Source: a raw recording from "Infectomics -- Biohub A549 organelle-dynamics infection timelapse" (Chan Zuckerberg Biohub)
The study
Live A549 human lung adenocarcinoma cells carrying fluorescent reporters were filmed in 3D over time on Mantis, a label-free and light-sheet fluorescence microscope. There were three conditions: uninfected (no virus or vehicle), dengue virus at MOI 5 and Zika virus at MOI 5, with 81 fields each, one well per condition.

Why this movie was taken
It is one of the Zika fields from this systematic collection, not chosen for what it shows, and may be uneventful. Left panel: fluorescence, green = CAAX-mScarlet (plasma membrane), magenta = H2B-IFP (nucleus). Right panel: label-free phase of the same field, one plane. There are 11 frames, 120 min apart, from 5 h to 25 h after infection (taking the archive's 'hours post perturbation' as the first frame); 0.260 µm per pixel. No channel reports which cells are infected. Fluorescence is a projection that may not span the cells' whole depth, shown at fixed contrast with gamma 0.7; the brightest parts can saturate. Bleaching, drift and focus are not corrected. Fields of one well can overlap, so they are not independent replicates.

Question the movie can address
Do cell shape, plasma membrane, nuclei, cell number or label-free texture change between 5 and 25 h after Zika virus addition, and if so how and when?

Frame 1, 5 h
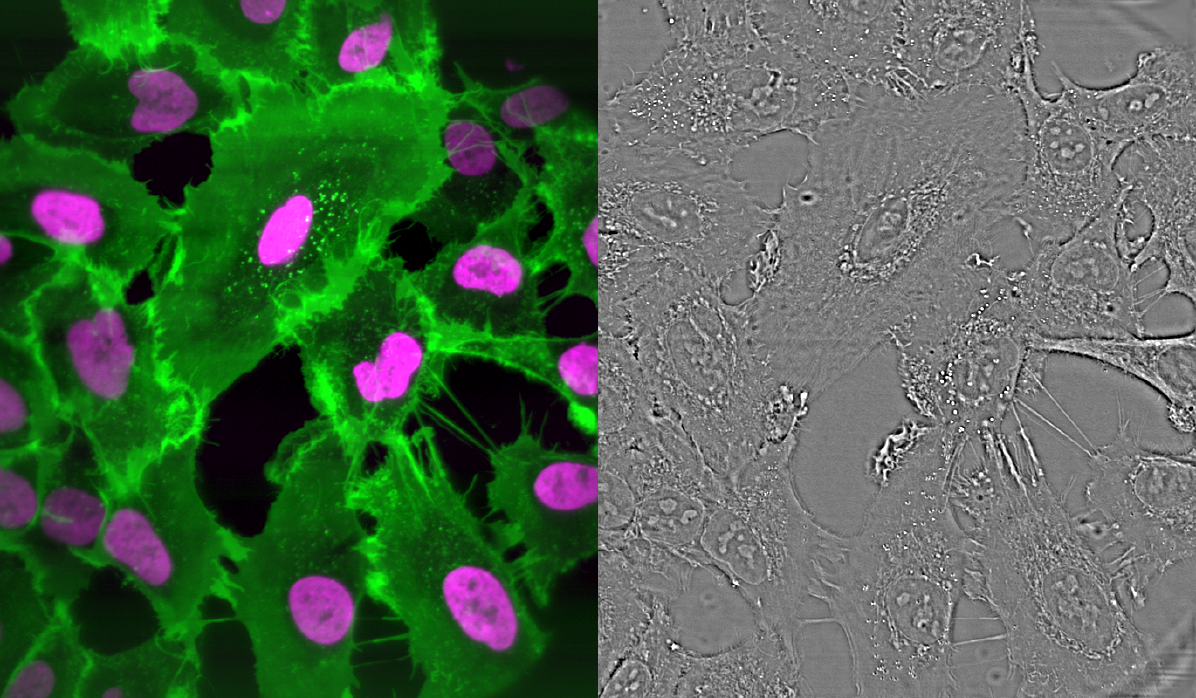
These are A549 lung adenocarcinoma cells growing as a loose epithelial sheet, each flattened on the substrate and linked to its neighbours. CAAX-mScarlet is a lipid-anchored reporter on the inner face of the plasma membrane, so it outlines folds, protrusions and membrane taken inside; H2B-IFP marks chromatin. Zika virus is known to enter by endocytosis and copy its RNA on remodelled ER near the nucleus, and in many cell types it later causes vacuoles, rounding or death. Neither reporter labels virus or ER, so infection can only be inferred from such secondary changes.

At 5 h the cells look healthy and adherent. Nuclei are smooth ovals or indented, with nucleoli clear in phase and no condensed mitotic or fragmented chromatin evident. The sheet is incomplete: cells bordering the gaps carry ruffles and fine spikes, and taut membrane fibres bridge to neighbours, probably filopodia or retraction fibres left as cells moved apart. One very broad cell holds many CAAX-positive puncta around its nucleus, probably endosomes or lysosomes carrying internalised membrane. Uninfected cells do this too, so the puncta are not evidence of virus. Reporter levels differ between cells, most likely through expression, and this frame is the baseline.

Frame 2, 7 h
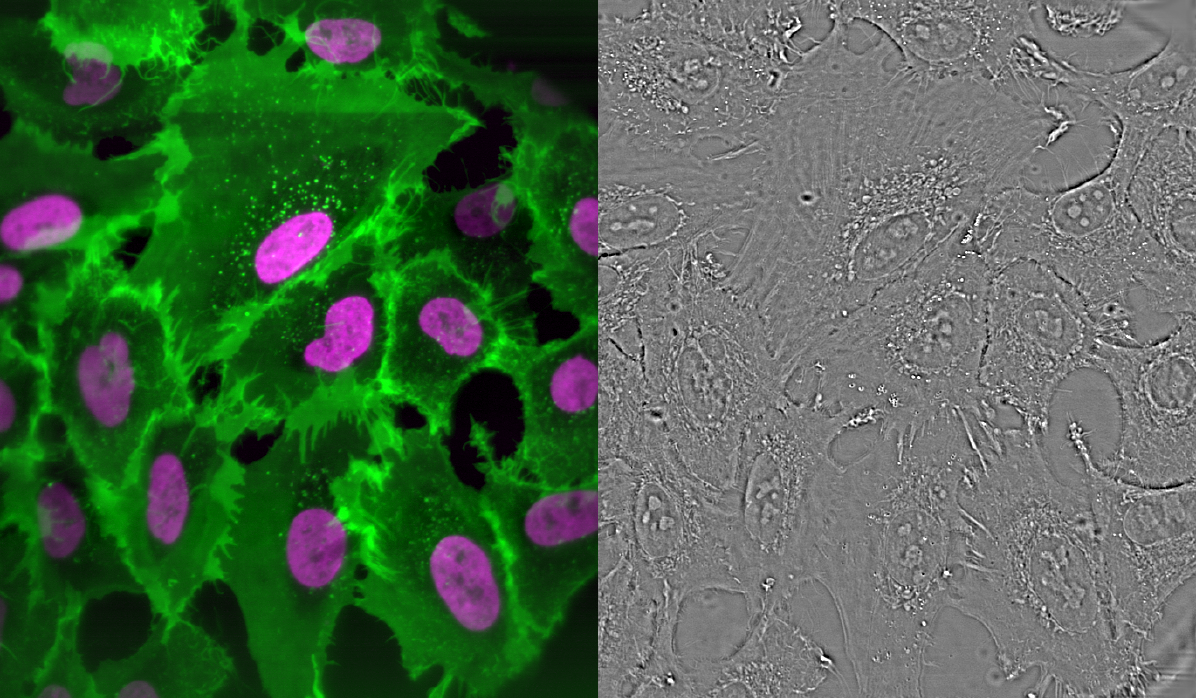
The cells are closing the largest gap by migrating and spreading into it. The cell below the gap is the one advancing: its nucleus has moved roughly 16 µm toward the cell with the indented nucleus, which has itself slid about 15 µm sideways under the broad cell, and broad, spike-edged CAAX sheets now fill most of the space between them. The neighbour that moved in beside the indented cell, its nucleus shifting by roughly 17 µm, now shares a continuous membrane border with it, and the taut bridges between cells are mostly gone. Nuclei move in different directions, so stage drift cannot explain this. Underneath is probably actin-driven lamellipodial advance followed by cadherin contact, ordinary A549 behaviour. Other gaps open or persist, so the sheet is rearranging rather than simply filling.

The broad cell keeps its perinuclear puncta, now mostly on one side beside a granular zone in phase, consistent with trafficking of endosomes or lysosomes. H2B is dimmer in several nuclei, which bleaching or flattening could cause. Chromatin looks intact, with no rounding, death or division evident, so nothing points to a viral effect.

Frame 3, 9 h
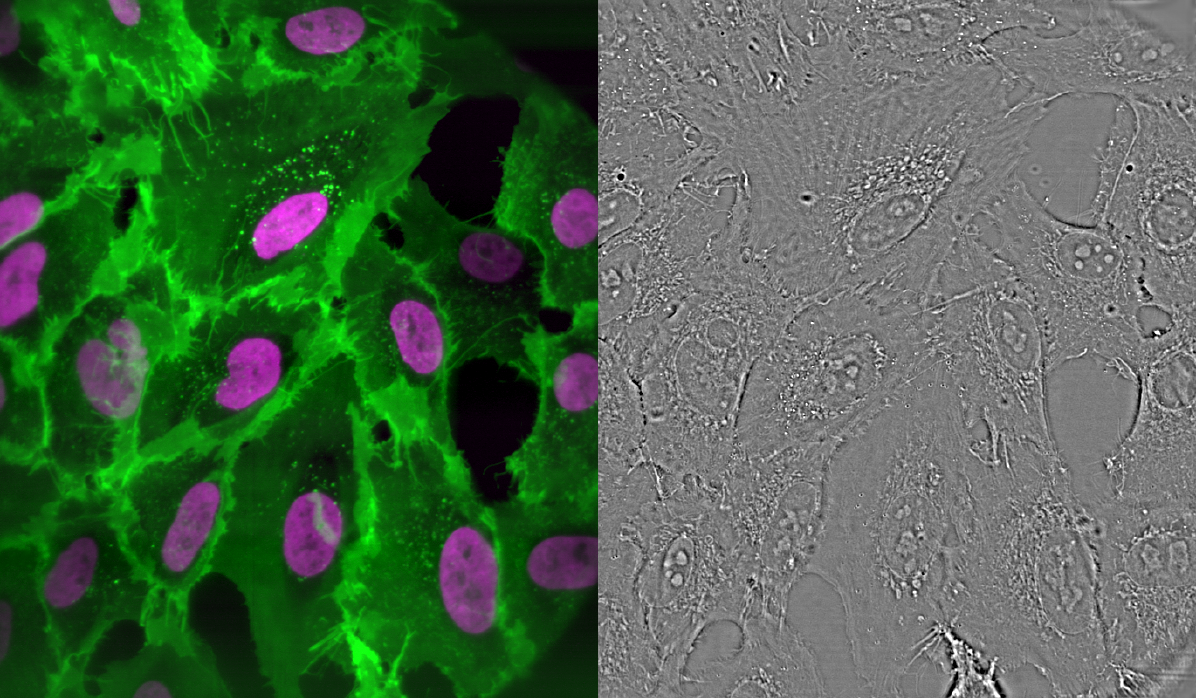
The sheet keeps remodelling through cell migration, and the cell with the indented nucleus is the main mover. Its nucleus has travelled roughly 26 µm, and its separation from its former neighbour has grown from about 28 to 45 µm, while the cell below has pushed a broad CAAX sheet up into the vacated space. The two now meet along a continuous, spike-edged band, where their membranes probably overlap, and most of the small holes between them are gone. Meanwhile, the gap beside the broad cell has roughly doubled in area, and the one further down has lost the protrusion that reached into it, so cells are retracting as well as advancing.

The broad cell's puncta are now packed more tightly on one side of its nucleus, matching a denser granular zone in phase, probably through dynein-driven clustering of endosomes or lysosomes. CAAX folds now cross a dim, lobed nucleus to the left; these could be surface ruffles above it or membrane in nuclear grooves. Nuclei remain intact, with no evident mitosis, vacuolation or rounding, so nothing distinguishes infection from ordinary A549 behaviour.

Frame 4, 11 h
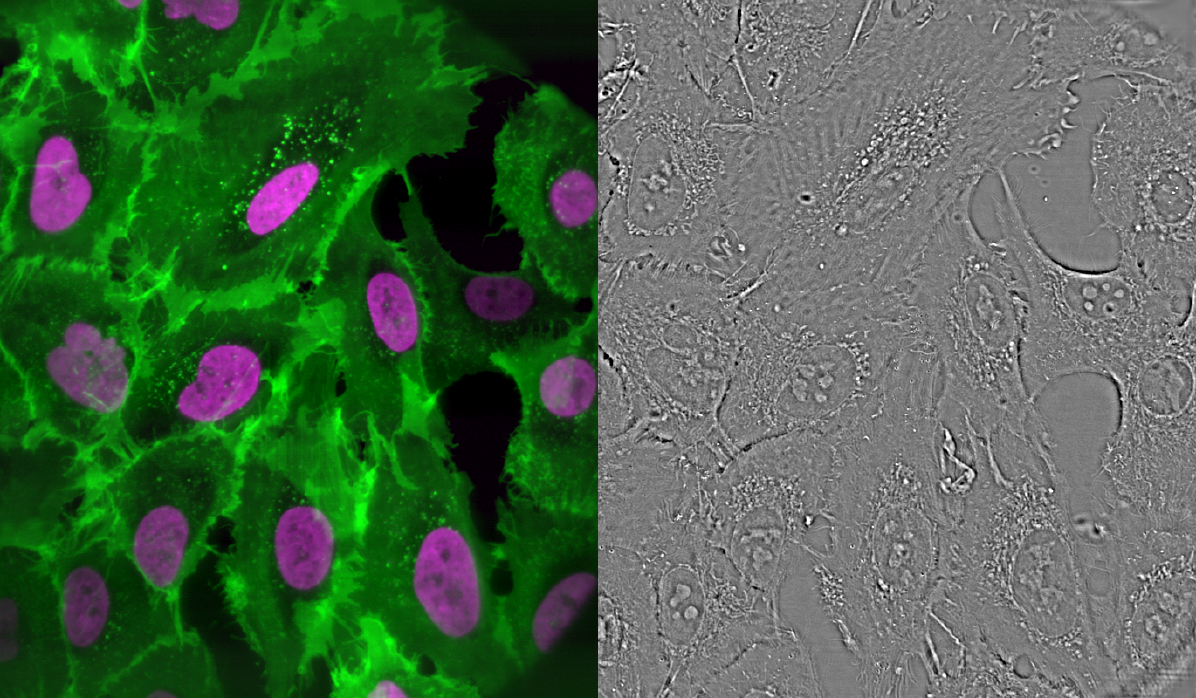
The broad cell is now the one advancing: its CAAX-rich edge has spread roughly 10 µm into the large gap, ending in a scalloped margin that phase also shows, probably lamellipodia pinned between adhesions. The dim-nucleus cell facing it has shifted away, leaving a thin, taut arm with smooth concave edges, as expected when a tense cortex is held at a few attachment points. A cell from the left has moved in and closed the slit beside the broad cell, and the lower gaps have shrunk.

The broad cell's puncta and phase granules have spread along its nuclear long axis, so the tightening I noted at 9 h was transient. In the cell with the indented nucleus, puncta lie on the concave side, where the centrosome and endosome recycling region often sit. The dim nucleus remains clearly lobed with fewer CAAX folds over it, so the lobes are nuclear shape; they predate this interval. No rounding, death or mitosis points to infection.

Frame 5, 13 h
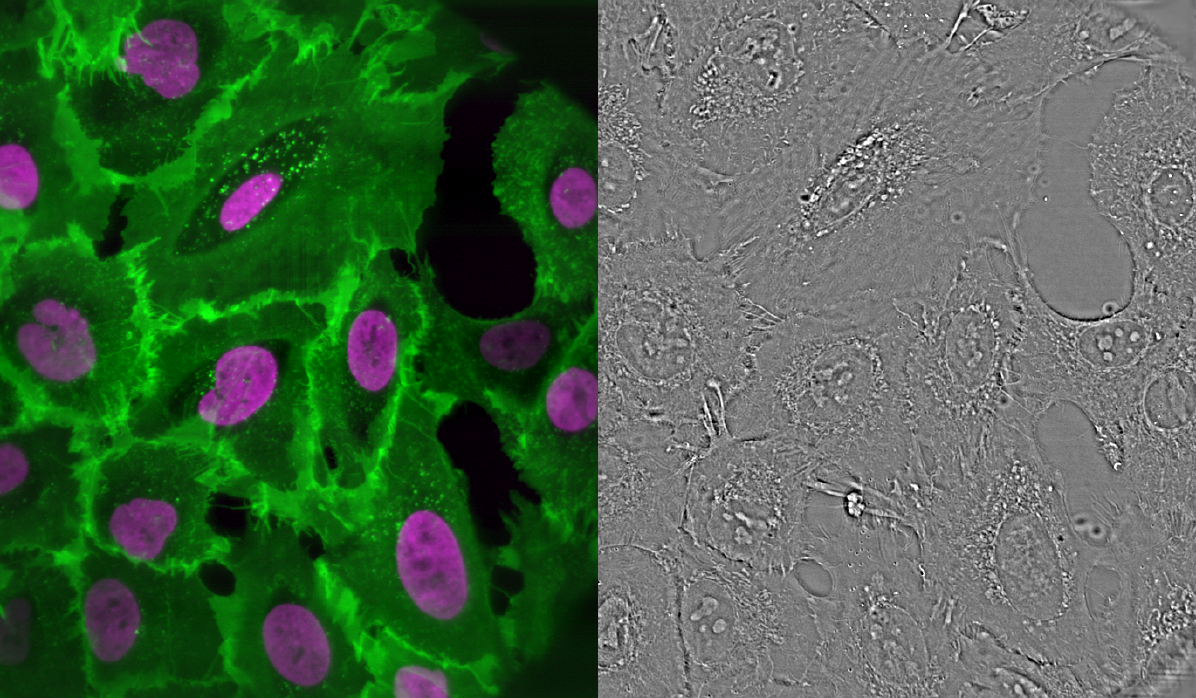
The broad cell has stopped advancing and is drawing its organelles inward. Its edge has withdrawn roughly 5–8 µm from the large gap, losing its scallops, and its CAAX puncta and phase granules now fill a sharply bounded, CAAX-poor spindle around a nucleus that looks about 15% shorter. Probably its thick, organelle-rich centre has contracted and separated from the surrounding flat lamella. A fainter CAAX-poor zone surrounds the indented nucleus too. Zika can reorganise perinuclear membranes, but contraction alone could do this, and phase shows no clear large vacuoles.

Rearrangement continues elsewhere. A cell from above has moved in with a broad, probably overlapping CAAX front, while its left-hand neighbour has moved away, and a slit beside the broad cell has reopened, so the closure I noted at 11 h did not last. The central lower cell appears to have migrated about 25 µm downward, leaving small gaps. Nuclei remain intact, with no evident mitosis, rounding or death.

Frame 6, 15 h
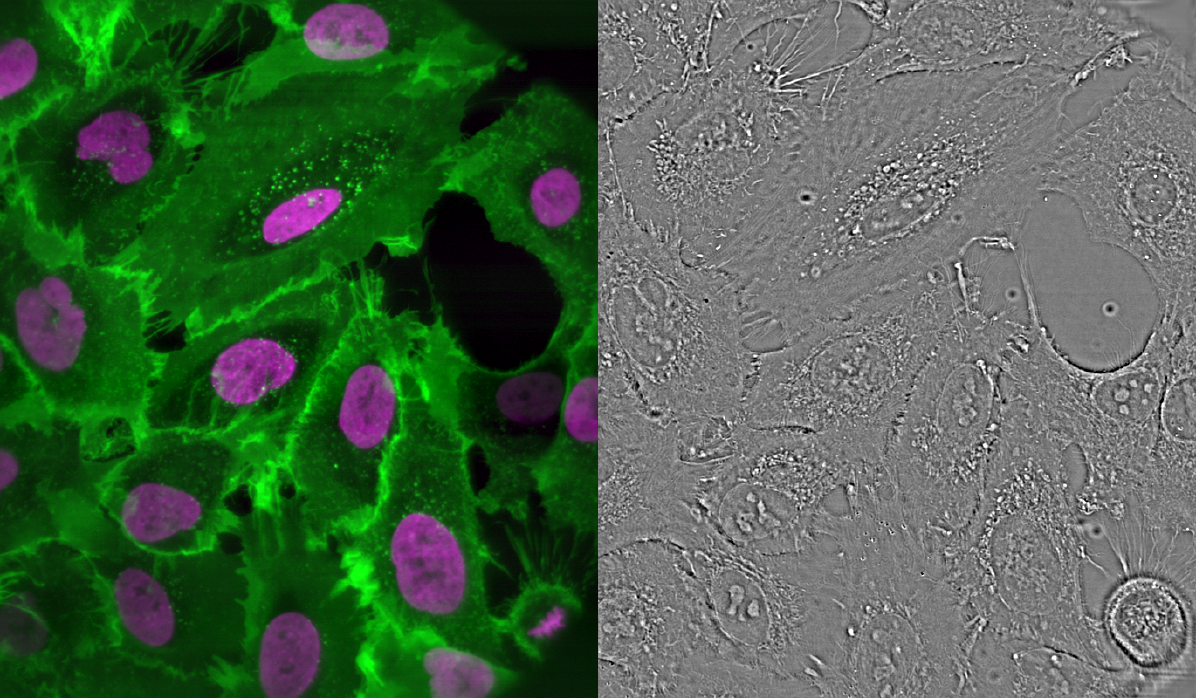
A cell at the lower right has entered mitosis, the first seen here. It has rounded into a compact sphere, sharply ringed in phase, and its H2B has condensed into a short bar, most likely a metaphase plate seen edge-on. CAAX-positive retraction fibres still radiate to where the flat cell was attached; probably CDK1 activity dismantled its adhesions while cortical tension rose. The single compact bar argues against apoptotic rounding. Division shows cycling continues but does not tell us whether this cell is infected.

The broad cell has re-extended only in part. Its nucleus is again about 24 µm long, so that shortening was reversible, but the CAAX-poor, puncta-filled spindle around it is still sharply bounded; it reports where organelles are packed, not virus. The cell has moved toward the large gap and met the cell opposite, closing the gap's upper part, while an opening has formed below it. At the upper left, the cell with a notched nucleus that came in from above has migrated about 25 µm, apparently leaving retraction fibres across a new gap.

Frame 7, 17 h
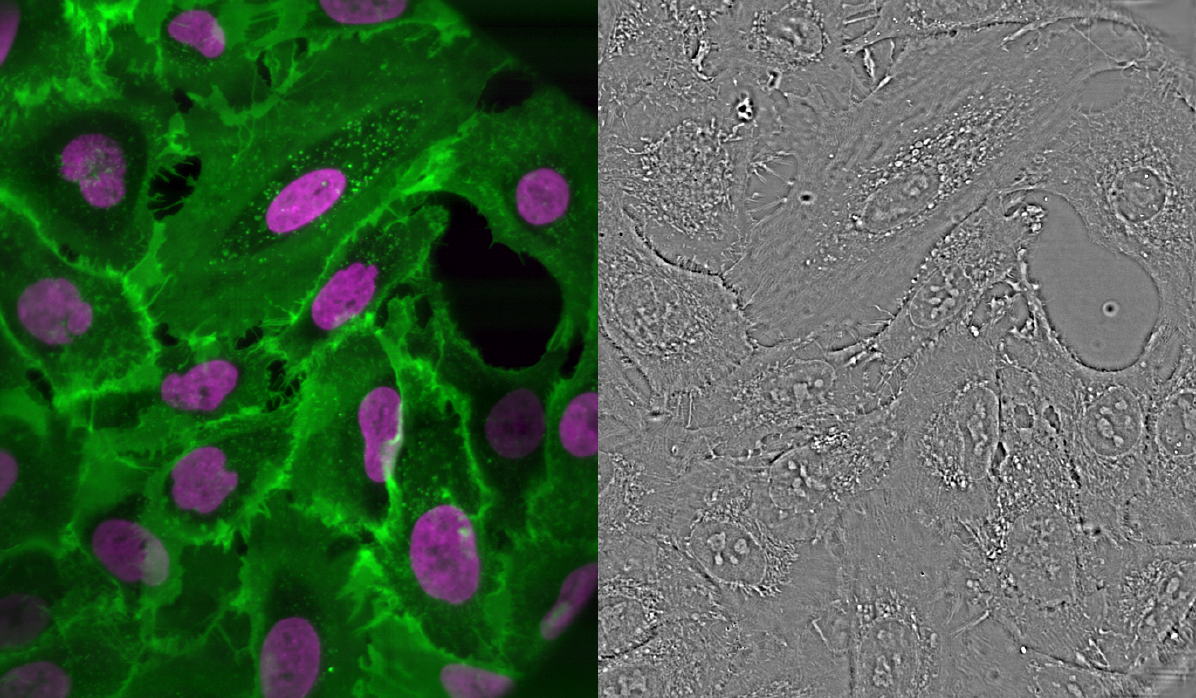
The cell with the indented nucleus has most likely divided within these two hours. Where its single large nucleus lay there are now two smaller H2B nuclei about 44 µm apart, and no other nearby nucleus seems available to supply the second, though division itself was not captured. The nucleus was the most mottled in the field at 15 h, possibly early chromatin condensation. Both presumed daughters have already flattened; the upper one extends along the broad cell into the edge of the large gap, and small openings crossed by CAAX fibres lie between them, probably left as they pulled apart.

The mitotic cell at the lower right is no longer rounded. Flattened membrane and an elongated interphase-like nucleus occupy its site, consistent with mitotic exit and respreading, but a second daughter cannot be identified.

A neighbouring nucleus is now narrowed beside a dense CAAX ridge, probably squeezed by an overlapping cell edge. The notched-nucleus cell at the upper left shows a sharper CAAX-poor perinuclear zone and newly clumped H2B, so it may be preparing to divide; the broad cell keeps its own zone with smooth chromatin, so the zone alone is not a sign of mitosis. Proliferation and crowding explain this interval without invoking Zika.

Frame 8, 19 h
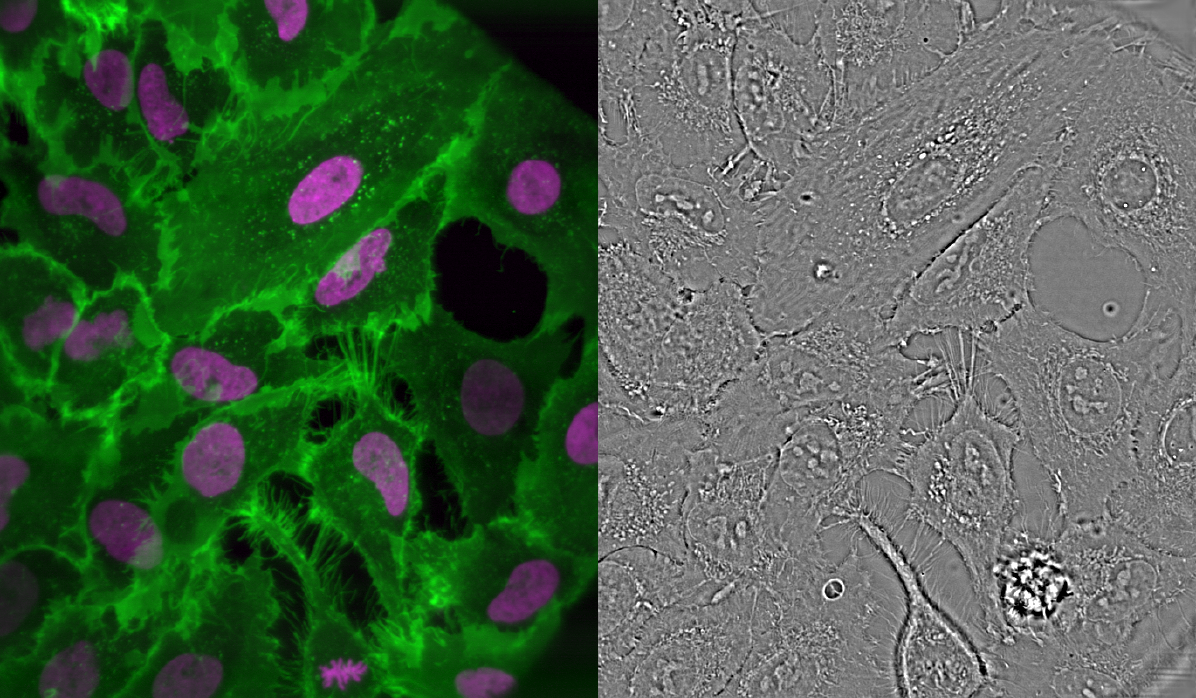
Another cell, at the lower edge, is in mitosis, and it has been caught while still rounding. Its H2B is condensed into a jagged band, probably a metaphase or late prometaphase plate, while its formerly flat lamella has collapsed into a thin tail fringed with CAAX retraction fibres. Mitotic adhesion loss thus opens gaps in the sheet. At the left, two smaller, ragged nuclei separated by a CAAX border now lie where one large nucleus was, most likely another division that was not captured. Above them, the nucleus whose H2B was clumped at 17 h has been replaced: three smaller, smooth nuclei occupy the area, none with as much H2B, so that cell probably divided too, although one nucleus may have come in from the edge.

A refractile, blebbed cluster has appeared at the lower right, with vesicular CAAX but no clear H2B. It sits where the largest nucleus lay at 17 h, and no nucleus of that H2B content remains nearby; the one to its right holds only about a third as much. That cell has probably died, though settled debris is not excluded. This does not identify Zika as the cause.

The squeezed nucleus has widened as the ridge beside it disappeared, the broad cell's CAAX-poor spindle is fading, and the large gap keeps shrinking.

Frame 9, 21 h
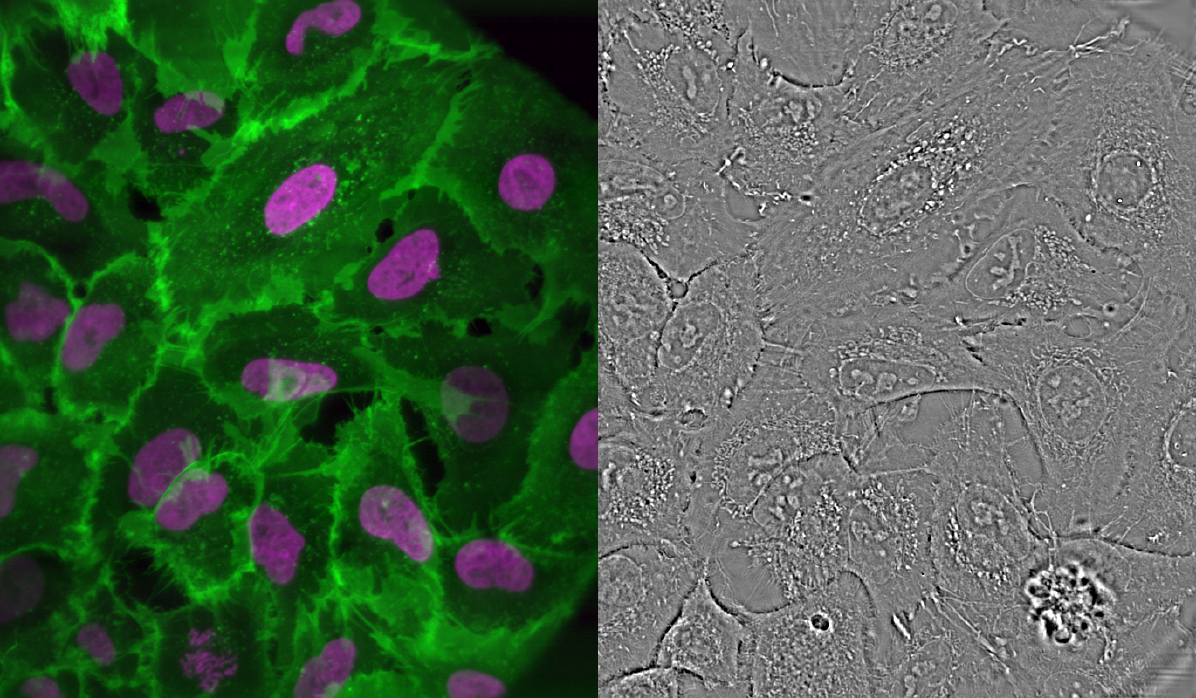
The sheet has sealed its largest gap, and proliferation is helping to close it. The presumed upper daughter of the indented-nucleus cell has spread into the space, its nucleus moving roughly 12 µm and becoming broader and smoother, and only small holes remain. The left-hand pair of nuclei has also lost its ragged outline and lies on either side of a CAAX border, supporting the uncaptured division inferred at 19 h.

The mitotic cell at the lower edge has lost its tail, and flat, granular cells now fill most of that site. There is one more interphase nucleus nearby, consistent with division and respreading, though I cannot say which are daughters. To its left another cell has clumped, thread-like H2B and no clear nuclear outline in phase, probably prometaphase before full rounding.

CAAX sheets now cross parts of several nuclei, suggesting neighbours overlap as crowding increases. The refractile cluster persists without clear H2B, favouring remains or debris. Continued cycling and spreading show no Zika-specific change.

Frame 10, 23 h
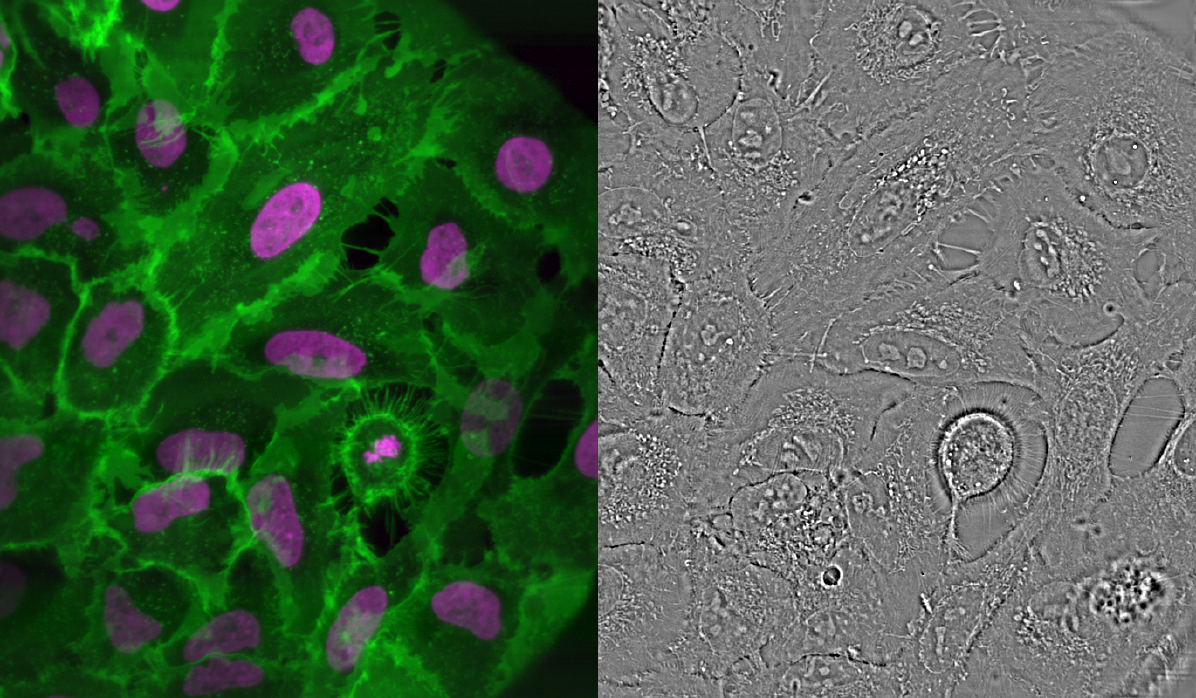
Cell division is again reshaping the sheet. A lower-central cell that was flat and spiky, most likely the one bordering two holes at 21 h, has rounded into a refractile sphere within two hours. Its H2B is condensed into an uneven clump with a smaller lobe, probably prometaphase or a plate with unaligned chromosomes. A dense CAAX fringe, plus one thicker tail in phase, keeps it tied to its old footprint. The clumped-H2B cell at the lower edge has been replaced by two small parallel nuclei, supporting prometaphase followed by division.

The seal I described at 21 h was temporary: the broad cell and the presumed upper daughter have moved apart, their nuclei now about 43 µm from each other instead of 33, leaving a fibre-crossed hole, and another gap has opened beside the dim nucleus.

At the left, a small H2B body lies beside a nucleus that was long and curved at 21 h, perhaps a separated lobe or micronucleus. The refractile cluster has shifted about 15 µm without clear H2B, so it is loose, as cell remains or debris would be. None of this is Zika-specific.

